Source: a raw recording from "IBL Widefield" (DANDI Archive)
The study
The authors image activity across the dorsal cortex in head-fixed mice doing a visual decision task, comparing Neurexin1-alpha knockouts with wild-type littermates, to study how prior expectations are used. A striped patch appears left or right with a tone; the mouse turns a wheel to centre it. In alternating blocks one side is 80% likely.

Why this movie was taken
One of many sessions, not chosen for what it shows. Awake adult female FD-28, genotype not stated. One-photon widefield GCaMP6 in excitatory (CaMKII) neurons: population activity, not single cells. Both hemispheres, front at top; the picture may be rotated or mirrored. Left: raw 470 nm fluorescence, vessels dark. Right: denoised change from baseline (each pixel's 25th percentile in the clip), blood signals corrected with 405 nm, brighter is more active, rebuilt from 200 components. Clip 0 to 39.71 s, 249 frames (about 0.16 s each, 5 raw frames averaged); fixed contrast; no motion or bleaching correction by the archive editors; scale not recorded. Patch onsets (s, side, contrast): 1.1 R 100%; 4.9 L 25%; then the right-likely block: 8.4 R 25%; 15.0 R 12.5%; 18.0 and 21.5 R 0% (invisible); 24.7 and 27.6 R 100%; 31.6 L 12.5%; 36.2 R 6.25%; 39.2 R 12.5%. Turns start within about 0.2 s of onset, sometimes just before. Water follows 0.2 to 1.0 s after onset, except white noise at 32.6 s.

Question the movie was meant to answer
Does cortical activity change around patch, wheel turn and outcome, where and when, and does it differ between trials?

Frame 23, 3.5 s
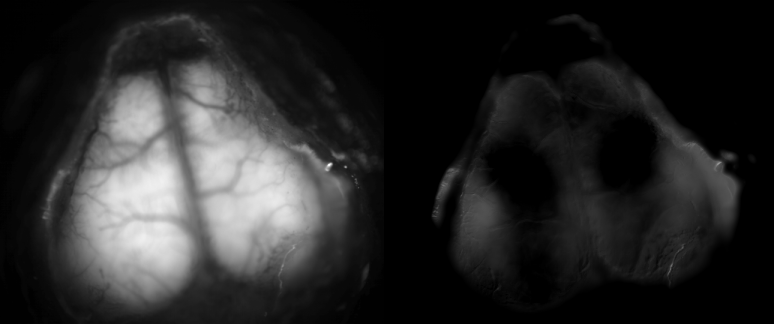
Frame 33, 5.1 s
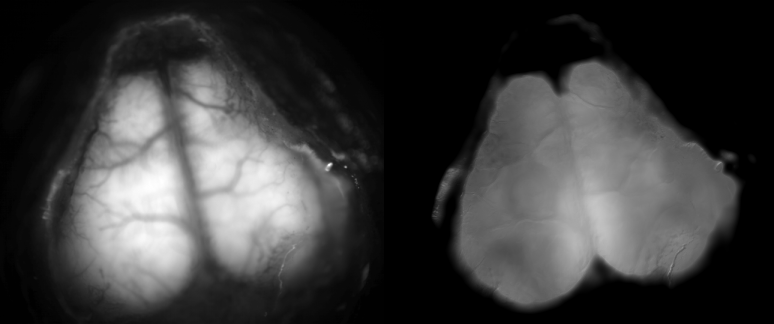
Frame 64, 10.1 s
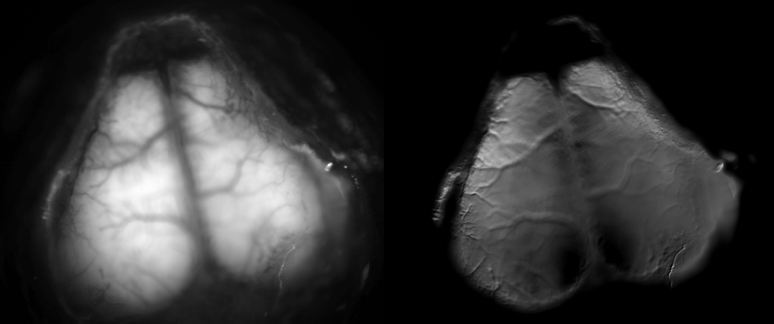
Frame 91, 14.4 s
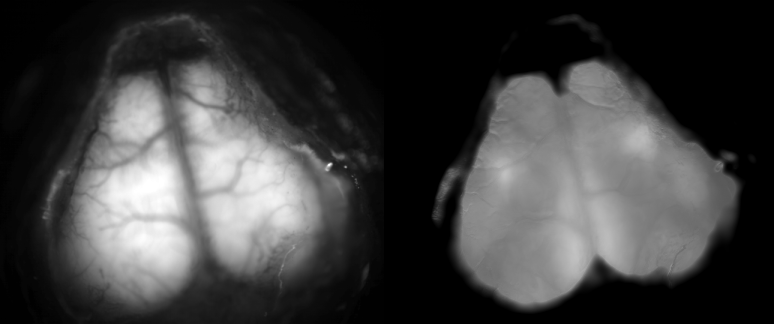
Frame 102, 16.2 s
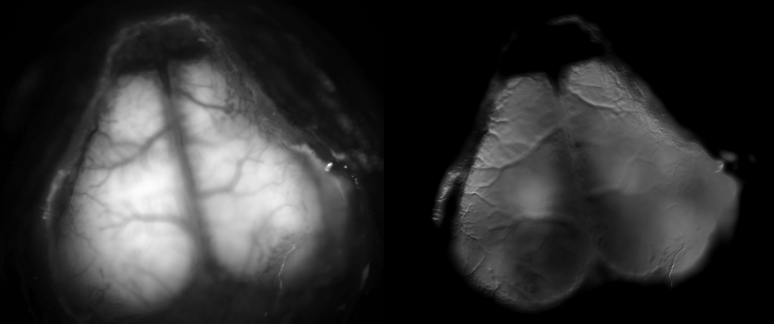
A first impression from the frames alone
Paired sensorimotor silence repeatedly precedes the next patch and is followed by posteromedial activation. Seen: both sensorimotor areas fall quiet at 3.5, 13.8, 17.3, 24.0, 27.2 and 34.9 s, about 0.4 to 1.4 s before the next patch. After several of these (3.8, 14.4, 24.2, 35.2 s), posteromedial cortex becomes active. Known: the task in this design waits for wheel stillness before showing a patch. Inference: the mouse's own quieting may help determine when a patch appears, so patch onset samples a selected brain state, not a random one. This would confound comparisons of pre-patch activity meant to reveal expectation. The silence-to-posteromedial sequence could be a stillness or arousal transition.

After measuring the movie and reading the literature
Movement areas quieten together between trials
In most gaps between trials, the left and right movement areas of this mouse's cortex quieten together, usually about two seconds after the outcome and about one second before the next picture, but this short clip cannot say whether the past trial or the coming picture sets the timing, and no special posteromedial signal reliably follows.

The tests this claim most needs could not be run or lacked power. There is no wheel, lick, paw or pupil trace, so stillness is never seen, and my shuffled-interval test, meant to separate the past outcome from the coming patch, missed most planted dips.

What is seen is that the two sensorimotor areas quieten together between trials. The signal 1.4 to 0.4 s before a patch is below the clip median in 8 of 10 trials, and in the raw 470 nm picture in 9 of 10, but in the lowest quarter in only 5 of 10. On average it is lower than at shifted times (p about 0.009). This rests on a few deep troughs: without the two deepest p is 0.07, without three 0.17. The whole cortex drops too, and correcting for sub-pixel image shift gives p = 0.07. Of the first reader's six times, 27.2 s is not a silence in level.

The minimum came 1.9 to 2.6 s after water or noise in 9 of 10 intervals, and about 0.4 to 1.4 s before the next patch in 8 of 10. The outcome clock looks tighter if the one 5.6 s interval is left out, the patch clock if it is kept, and in the raw and global-subtracted traces they are nearly equal. In that long interval activity returned, then trough and patch both came late, as a stillness timer reset by movement would produce. I favour ordinary fading of turn, outcome and probably lick activity, followed by a patch that the task delays until the wheel is still, at about 60%. That is inference.

The posteromedial sequel is not supported: 3 of 6 listed times exceed the usual between-trial maximum, the rise after troughs is at chance (p = 0.45), and one peak precedes its trough. Subtracting the global mean gives 5 of 6 and a weak lagged relation, but can itself create opposition between regions.

Could processing produce it? Averaging five frames blurs timing by about 0.16 s and cannot make the troughs. The fixed display clips two of them, hiding depth. The 200-component rebuild may smooth their outlines. Blood signals remain possible, as the 405 nm trace is absent. The 40 s excerpt gives only ten intervals from one mouse.

The stillness rule is printed in IBL methods, and researchers use that window because movement is minimised and test for posture. The nearest paper I opened, PMC7758730, describes slightly lower fluorescence before Choice trials and a somatomotor-weighted state during enforced stillness. The source preprint was not found. What remains new is a timing detail needing the full session.

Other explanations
1. Stillness gate selects brain state: patch timing tracks the moment the mouse settles, beyond ordinary post-trial decay. For: documented 0.4-0.7 s rule with timer reset; 8 of 10 minima about 0.4-1.4 s before the patch; the one long interval fits. Against: two minima lead by only 0.13 and 0.38 s; compared with shorter surrogate intervals, true pre-patch windows were lower in only 4 of 7, mean difference about zero (-0.0007). No stillness measure. About 25%.
2. Arousal-like switch, sensorimotor off then posteromedial on. For: frames 24-26 and 150 look like it; 5 of 6 after subtracting global mean. Against: 3 of 6 in the corrected trace; rise at chance, p = 0.45. About 5%.
3. Image motion, imperfect blood correction or haemodynamic undershoot. For: shift correlates 0.69 with sensorimotor minus global and -0.64 with posteromedial minus global; motion regression weakens the pre-patch effect to p = 0.07. Against: shift at most 0.2 px, smooth bilateral holes. The raw 470 nm signal also contains blood signals, so it cannot exclude that source, and the 405 nm trace is not supplied. As the main cause about 10%; a partial contribution is plausible.

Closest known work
Nearest: PMC7758730 (passages opened). Widefield in wheel tasks, restricted to the enforced stillness before the stimulus; baseline fluorescence slightly lower before Choice trials; state effects global and strongest in somatomotor cortex. Same: low, somatomotor-weighted pre-stimulus state. Differs: 3-6 Hz power and engagement, not time since outcome.
PMC12408363 (passages opened): same task; 400-700 ms hold-still period; decodes priors at -600 to -100 ms because wheel movement is minimised; tests an embodied prior with video. Same confound considered.
PMC8137147 (passages opened) and PMC12408349 (passages opened): same stillness rule; the former says movement resets the timer.
PMC8324299 (passages opened): widespread movement-related activity, stillness before stimulus.
PMC6510533 (passages opened): bilateral ongoing activity during wheel hold, strongest near midline.
PMC10120783 (passages opened): activation below rest at motorised stopping; locomotion, not wheel.
Left as new: only the timing of paired troughs between outcome and patch, in one mouse and ten intervals.

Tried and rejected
Withdrawn: the shuffled-interval result (p = 0.54; relative to global p = 0.07) as evidence against patch locking, because synthetic dips of 0.01, 0.02 and 0.04 were found in only 4, 4 and 5 of 12 runs, with 2 of 12 false positives. Withdrawn: rho 0.93 as evidence, since lead time contains interval length. Tried: removal of deepest troughs (weakens the effect), motion regression (p = 0.07), raw 470 nm, alignment to turn and previous patch (both looser than outcome for the corrected trace, SD without the long interval 0.31 and 0.29 s against 0.16 s). Trough depth against preceding peak (rho -0.36, p 0.31) and interval length (rho -0.59, p 0.07) were inconclusive.

